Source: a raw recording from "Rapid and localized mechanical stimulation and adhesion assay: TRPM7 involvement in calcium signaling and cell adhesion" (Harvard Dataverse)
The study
The authors vibrate the soft gel beside human umbilical vein endothelial cells (HUVECs) with a glass probe and record intracellular calcium. One series varies the gel coating; the other compares siRNA against the ion channel TRPM7 with non-targeting siRNA.

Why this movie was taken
It is one of many single-field recordings collected to compare conditions, not chosen for what it shows. The cell received TRPM7 siRNA 2 days earlier and sits on fibronectin-coated 20 kPa polyacrylamide at 37 °C. Left: DIC. Right: same field, YPet/ECFP ratio of the Cameleon FRET sensor (higher = more calcium), log scale: blue <=1.5, cyan 2.0, green 2.7, yellow 3.7, red >=5. Brightness follows sensor fluorescence; colour in dim areas is unreliable. 40x widefield, about 0.4 µm per pixel (inferred). 23 unevenly spaced frames over 0-414 s: frames 1-5 every 30 s, frame 6 at 210 s, frame 7 at 214 s, then every 10 s to 354 s, then 384 and 414 s. The stimulus (about 207 Hz, probe 6 µm from the cell edge per the paper) fell in the 120-210 s pause; it is not filmed and the probe position is not logged. Fluorescence is smoothed and background-subtracted, without bleach or drift correction.

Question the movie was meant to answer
Does the calcium ratio in this TRPM7 siRNA-treated cell differ before and after the vibration, and if so where, when and for how long?

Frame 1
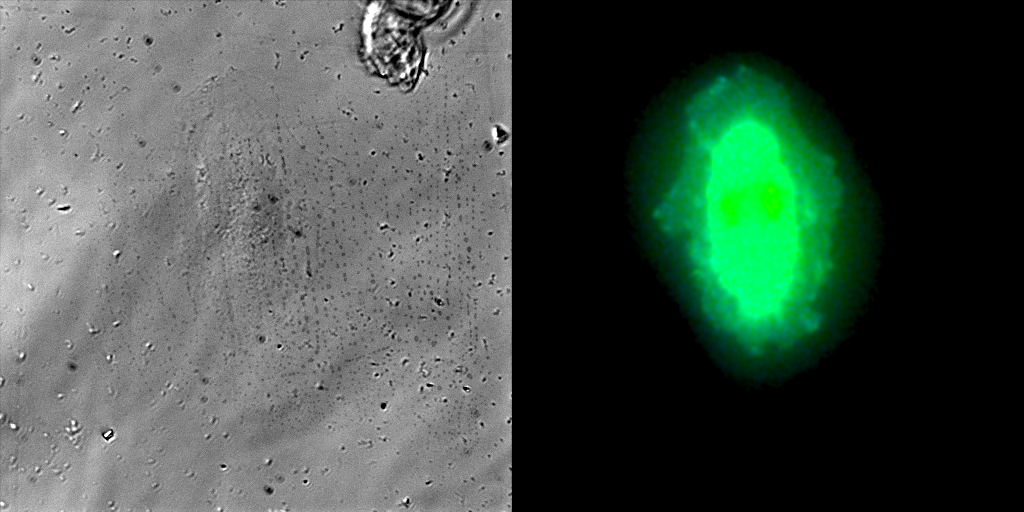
This is a single endothelial cell, spread thin on a fibronectin-coated gel and held by integrin adhesions that link the matrix to its actin cytoskeleton. Endothelial cells keep cytosolic calcium near 100 nM by pumping it out of the cell and into the endoplasmic reticulum. Mechanical force can raise it through channels in the plasma membrane, often amplified by IP3-triggered release from the reticulum. TRPM7, a calcium- and magnesium-permeable channel fused to a kinase, is one candidate force-sensitive entry route. The siRNA should have depleted it, though nothing here shows how completely. Vibrating the gel will test whether the cell still raises calcium when pulled through its adhesions.

Before stimulation, the cell looks to be at rest. The Cameleon ratio is moderate and fairly even through the thick cell body, roughly 2.4, with no local hotspot at the margin. The thin periphery reads slightly lower (about 2.3) at one end and in a small side lobe, but slightly higher than the body along the opposite flank; such a side-to-side tilt in weak signal is more likely residual channel misalignment or background than a calcium gradient. Two central patches, each roughly 8 by 12-17 µm, reach about 2.7; they probably lie in or beside the nucleus, where sensor environment or thickness could shift the ratio without a real calcium difference. DIC shows a flat, granular cell without obvious blebbing. One frame cannot exclude slow spontaneous oscillations, so the next baseline frames matter.

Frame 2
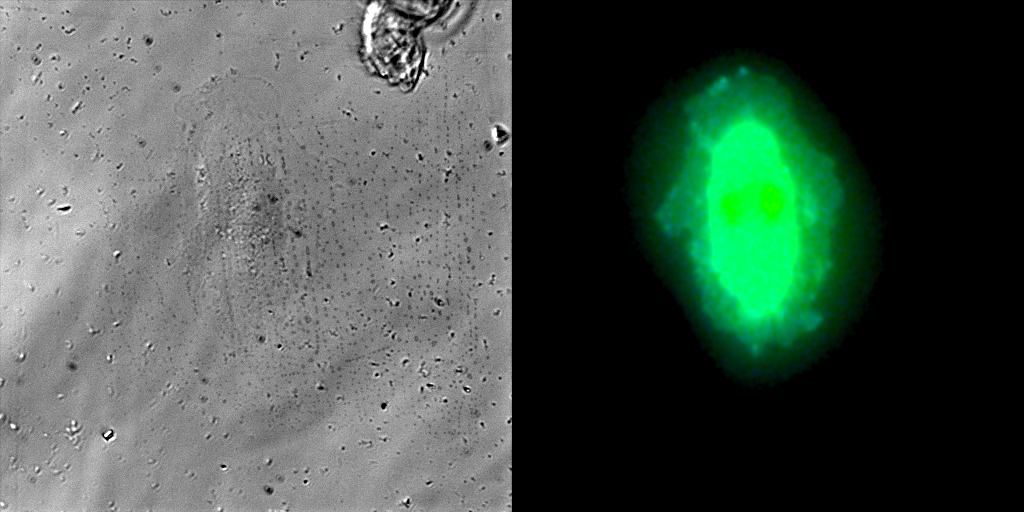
The cell holds its resting calcium steady, so entry and leak appear balanced by extrusion and reuptake into the reticulum. The Cameleon ratio in the cell body is still about 2.4, and no rise starts at the margin or spreads inward. By the recording schedule this second frame falls at 30 s, so the pair would miss a calcium transient that rose and fell between them, or a slow oscillation.

The two central patches stay in place at about 2.7. Brief local release from the reticulum would probably have faded or moved over this interval, so their persistence favours a fixed structural or sensor-related cause, though a sustained local calcium difference remains possible. The slight peripheral differences are within the noise of the weak signal there.

Most of the thin margin stays spread, but the cell is already drawing in the tip of a small side lobe by about 1 µm, probably as a weakly anchored protrusion lets go and is pulled back. This edge movement comes before any stimulus, so it is part of the cell's own baseline behaviour. This steadiness in calcium says nothing yet about whether losing TRPM7 alters the response to force.

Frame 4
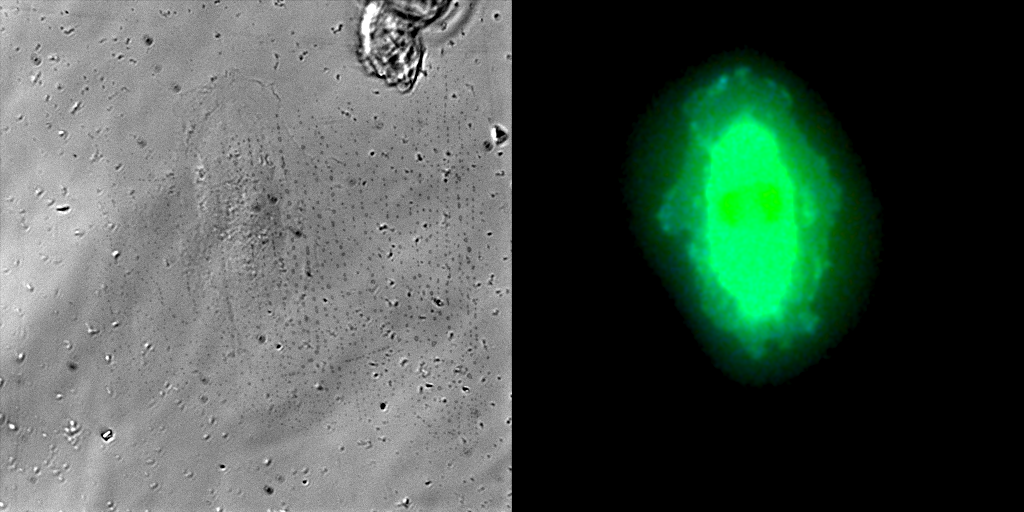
The cell keeps its calcium set point while remodelling its thin edge, folding it at one end and pulling it in on a flank. By the recording schedule these frames run from 30 to 90 s, still before the vibration. The Cameleon ratio in the cell body stays near 2.4, with no front or lasting hotspot, so resting entry and removal still look balanced; a transient shorter than the 30 s sampling could be missed.

At one end of the long axis, the cell's margin becomes a sharper, folded contour in DIC, and the sensor signal gathers into a broken rim along the same edge. The lamella is probably ruffling there, as branched actin pushes and lifts the membrane, thickening it locally. The rim shows no higher ratio, so its extra brightness more likely reflects more sensor-containing cytoplasm than calcium entry.

On the flank opposite the side lobe, the cell starts to withdraw a broad shoulder, by roughly 1.5 µm between 30 and 90 s, while the side lobe shortens slightly more. Sparse endothelial cells go through minute-scale cycles of protrusion and retraction, with Rho active in the retractions [PMC11378911]; actomyosin pulling on loosened adhesions is the probable cause here too, with no calcium rise seen alongside it.

The two central patches and the faint bridge between them persist unchanged, still favouring a structural or sensor-related origin.

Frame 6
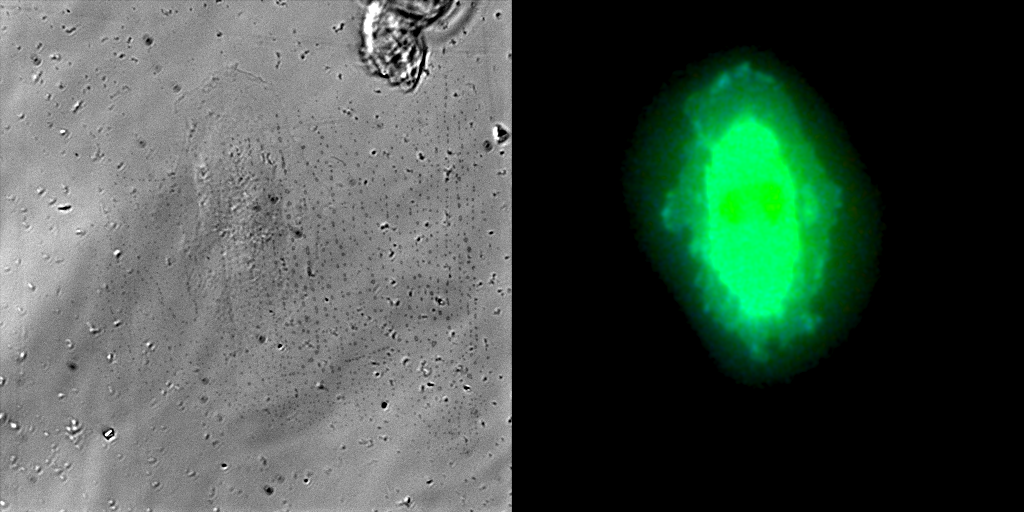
The cell comes through the pause reserved for vibration without a sustained rise in calcium. By the recording schedule these frames reach 120 s, the last before the pause, and then 210 s, at its end. The Cameleon ratio in the cell body remains about 2.4, no higher patch appears at any margin, and the two central patches hold near 2.7. Force-driven entry may have been too small to outpace pumping and reuptake. A transient may also have risen and cleared unseen, a response may still be to come, or little force may have reached the adhesions. Reduced TRPM7 could contribute, but one cell without its control cannot show that.

The lamella with the folded rim has changed shape: its tip is more pointed, pushed out by about 1 µm, and one flank is fainter, probably from continued ruffling, though refocusing may contribute. That edge was already changing before the pause, so vibration need not be the cause.

The cell also goes on pulling in its flanks. The shoulder loses almost 1 µm more by 120 s and about another 1 µm across the 90 s pause, while the side lobe withdraws by a similar amount and turns blunt. The shoulder moved faster before the pause than across it, so this looks like retraction already under way rather than a contraction set off by vibration. The cell stays attached elsewhere.

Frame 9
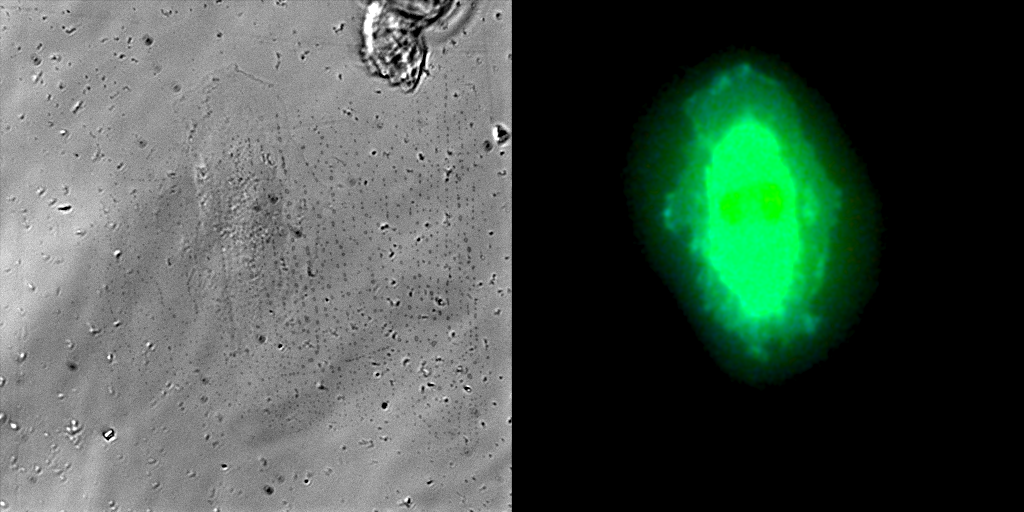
The cell goes on holding its resting calcium after the vibration window. By the recording schedule these frames run from 210 to 234 s, now only 4 to 10 s apart, and the Cameleon ratio in the cell body stays near 2.4 with neither a rise nor a decay beyond 1%. A delayed wave, or the falling tail of a large transient begun late in the pause, should have shown at this sampling. That weakens both explanations for the flat reading at 210 s, though a brief transient that cleared earlier in the pause remains possible, as does too little force reaching the adhesions.

The two central patches vary only within frame-to-frame noise. Their fixed position still suggests a structural or sensor-related origin rather than release from the reticulum.

The pointed lamella keeps its outline. The side lobe creeps in by about another 0.5 µm and the shoulder by less, so the slow retraction of the flanks goes on without any abrupt contraction after the stimulus.

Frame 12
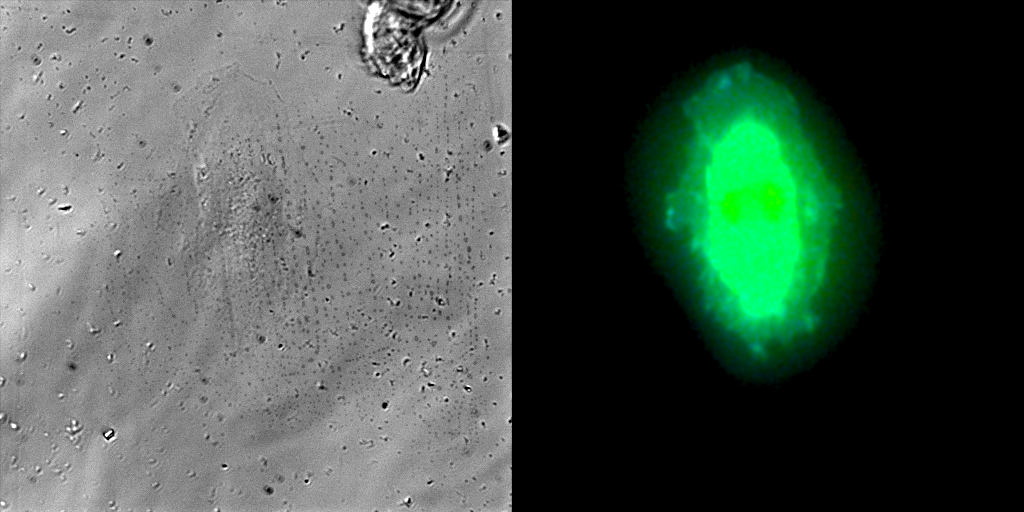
The cell still shows no delayed calcium response. By the recording schedule these frames run from 234 to 264 s, reaching about 54 s after the vibration window. The Cameleon ratio in the cell body stays near 2.4 at each 10 s step, so resting entry and removal remain matched. A slow release from the reticulum, or sustained store-operated entry following an unseen release, would probably have lifted the ratio by now. Neither is evident, though a brief, fully cleared transient during the pause is still possible.

The two central patches and the faint bridge between them flicker slightly but stay in place, as before the pause.

The thin edge remains active. The cell pulls its side lobe in by about 1 µm in these 30 s, leaving a blunt end rimmed by small bright spots; the last adhesions at its tip have probably given way, and the retreating cytoplasm bunches up behind the edge. It started shortening before the pause, so the stimulus need not be the cause. Along the ruffled rim, sensor signal shifts from a broken line toward a small spot near the tip with little movement of the outline, so actin-driven folding probably continues there. The spots' apparently lower ratio is unreliable in such weak signal.

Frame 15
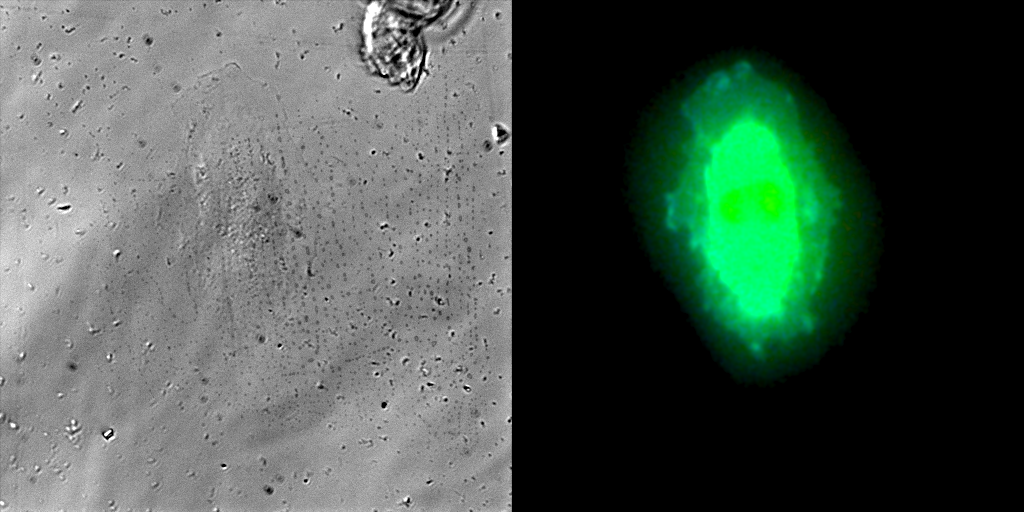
The cell keeps its resting calcium balance, now to about 84 s after the vibration window (264 to 294 s by the recording schedule). The Cameleon ratio in the cell body stays near 2.4 at every 10 s step, and neither margin nor centre starts a rise. If the vibration had left a lasting leak in the membrane or set off slow calcium oscillations with a period of tens of seconds, the cell should probably have shown it by now. A short transient that cleared during the pause remains possible. The two central patches and their bridge vary only within noise.

The thin edge stays active while calcium is flat. Sensor signal along the ruffled end and a small side lobe rearranges into slightly different spots and arcs, and DIC shows the end contour more sharply. Local actin turnover is probably folding the membrane there, though a slight focus shift may sharpen the contour. The margin neither advances nor retracts clearly, so ruffling here continues without a detectable cell-wide calcium change.

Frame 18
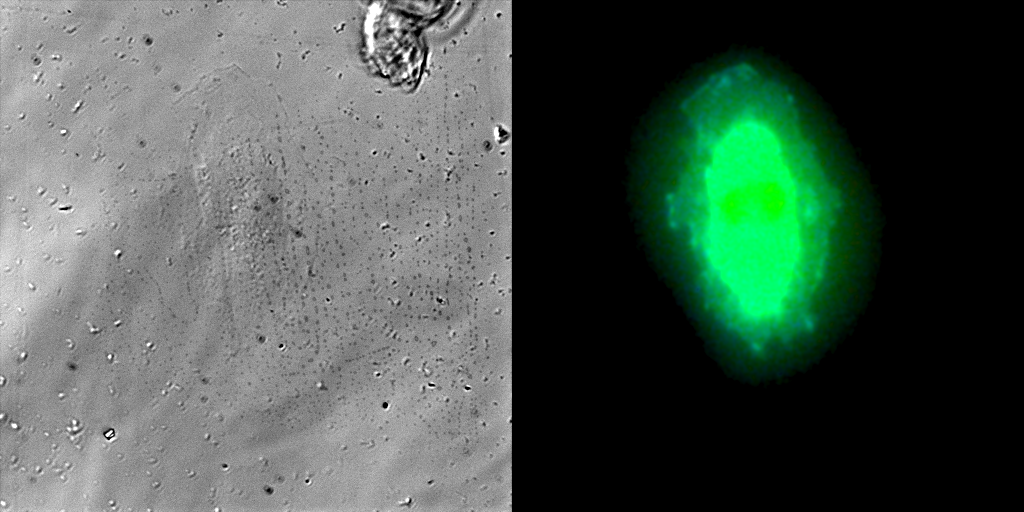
The cell still holds its calcium set point, now to about 114 s after the vibration window (294 to 324 s by the recording schedule). The Cameleon ratio in the cell body stays near 2.4 at each step, and no rise begins at the margin or around the two central patches, whose bridge varies only slightly. This extends the case against a late or slowly oscillating response, but cannot recover a brief transient lost in the pause or show whether TRPM7 depletion mattered.

The ruffled end keeps reorganising. The separate arcs of sensor signal near its tip flatten stepwise into a straighter, more continuous rim along the previously faint flank, which also shows more clearly in DIC. Small folds are probably relaxing or merging as actin beneath the membrane turns over, leaving a thin cytoplasm-filled ridge, though a slight focus change could contribute. The edge changes shape without clear advance or retraction, again with no detectable cell-wide calcium change.

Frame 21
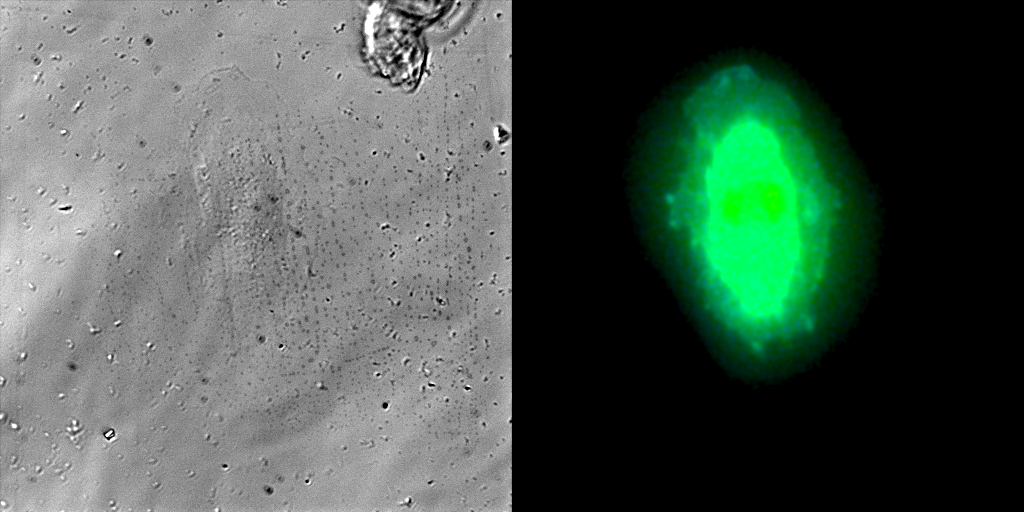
The cell still keeps its calcium at the resting set point, now to about 144 s after the vibration window (324 to 354 s by the recording schedule). The Cameleon ratio in the cell body stays near 2.4 through every 10 s step, with no start of a rise at the margin. The two central patches and their bridge only flicker in place.

The lamella at the ruffled end partly loses the straight ridge it had just formed. The ridge is still continuous 10 s into the interval, then fades along the flank by the next frame and stays faint, while signal near the tip remains. The flank contour in DIC weakens too. The fold has probably flattened as its actin disassembled, letting sensor-containing cytoplasm spread back into the thin sheet. A small focus shift could mimic this, although the side-lobe spots stay fairly distinct. The edge does not clearly retract, so this looks like a ruffle that lasted only tens of seconds, turning over without a detectable cell-wide calcium change.

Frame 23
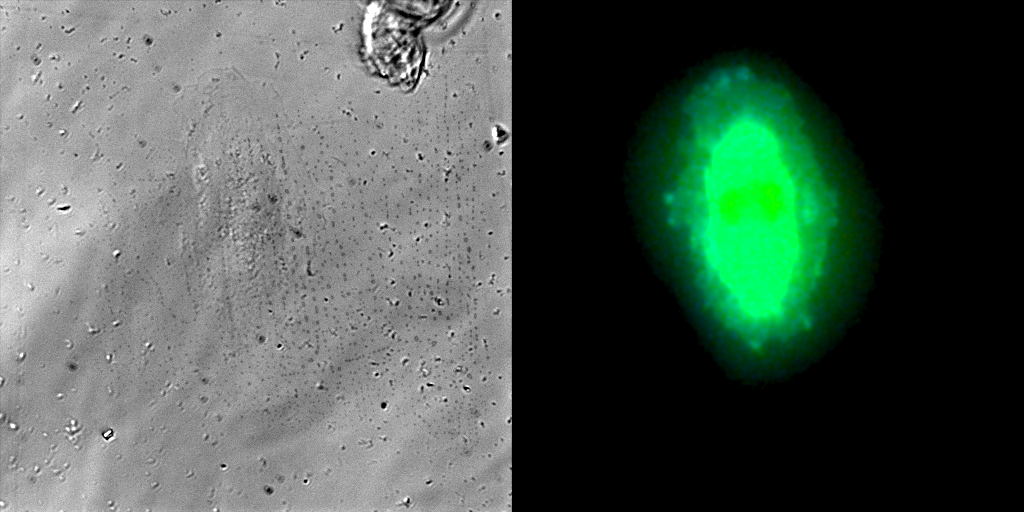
The cell ends the recording at the calcium level it started with. By the recording schedule these frames run from 354 to 414 s, about 204 s after the vibration window. The Cameleon ratio in the cell body is still near 2.4, and nothing rises at the margin. The bridge between the two central patches looks fuller in the last frame, but only within its usual flicker. No before-and-after difference is visible in this cell. A brief transient during the pause remains possible, and the final 30 s gaps could hide another. The cell never shows a clear calcium rise here, so its ability to respond is untested, and the flat trace cannot be credited to TRPM7 loss.

The lamella's ruffled end loses more of its rim, leaving a few spots near the tip over a diffuse sheet. Its folds are probably still flattening as actin turns over, though a small shift and refocus in the last frame may add blur. The cell stays spread, so its adhesions appear to be holding.

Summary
This endothelial cell spreads on fibronectin, probably through integrin adhesions that couple its actin cytoskeleton to the gel. Resting calcium reflects a balance between leak or channel entry and removal by membrane pumps and uptake into the endoplasmic reticulum. Force can upset that balance by opening channels, with possible amplification by store release.

By the recording schedule, the cell body's Cameleon ratio stayed near 2.4 from 0 to 120 s, at 210 s, through the dense sampling to 354 s, and at 384 and 414 s. No wave or oscillation appeared at the sampled times. Two central patches near 2.7 and a faint bridge between them persisted throughout.

The margin was more dynamic. A folded rim formed at one end by 90 s and was reshaped by 210 s. It became a straighter ridge between 294 and 324 s, then faded between 334 and 344 s, probably by actin-driven ruffling. Meanwhile the cell pulled in both flanks: a side lobe shortened by about 4 µm, from the first 30 s until about 280 s, and a shoulder on the opposite flank withdrew by more than 4 µm, fastest between 60 and 120 s. The spread area shrank by roughly 3-5%.

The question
The movie answers partly. No sustained before-and-after difference is visible: the mean cell-body ratio after the pause stays within about 0.5% of its baseline. Earlier work with this kind of gel vibration in HUVECs counted changes within 10% as no response [PMC3203865]. Thin-edge changes of about 1% have opposite signs at opposite ends, so they look like channel alignment rather than calcium. There is no response location or duration to report.

Five other recordings from this dataset, three with TRPM7 siRNA and two non-targeting, all show a raised ratio in at least part of a cell on the first frame after their pause, from about 9% to over 100% locally, lasting from roughly 30 s to minutes. TRPM7-siRNA cells can therefore still show a calcium rise after the stimulus, and a rise like most of these would have been seen here. The unfilmed 120-210 s pause could still hide a shorter or earlier one, and thin edges are too dim to exclude small local signals. Force delivery, knockdown and this cell's ability to respond are unverified, so the flat trace cannot be attributed to TRPM7 loss.

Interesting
1. Two central patches, about 16 µm apart, keep a slightly higher ratio from 0 to 414 s. Similar paired discs appear in a non-targeting cell, so they may be two nuclei or other nuclear or perinuclear structures where thickness, pH or sensor environment shifts the ratio; sustained higher calcium is less likely. I am confident they persist, but not of the cause. A nuclear dye, confocal imaging, a calcium-insensitive sensor and calibration with ionophore would test this.

2. The terminal ridge forms and fades within tens of seconds without a detectable calcium change in the cell body. Ruffling may need no cell-wide calcium signal, though local signals could be missed. I am moderately confident it is a ruffle, because focus could contribute. Imaging actin with a membrane-tethered calcium sensor, with and without Arp2/3 inhibition, would test this.

3. The two flanks retract by about 4 µm each with calcium flat, and both start before the vibration. The shoulder slows from more than 1.5 µm per minute at 60-120 s to under 1 µm per minute across the pause, so vibration did not start this and need not have sped it. Endothelial cells show Rho-linked retractions on a scale of minutes without such stimuli [PMC11378911], which probably explains it. I am fairly confident of the retraction, less of its cause. Paxillin and Rho-sensor imaging with sham-vibrated controls would test this.

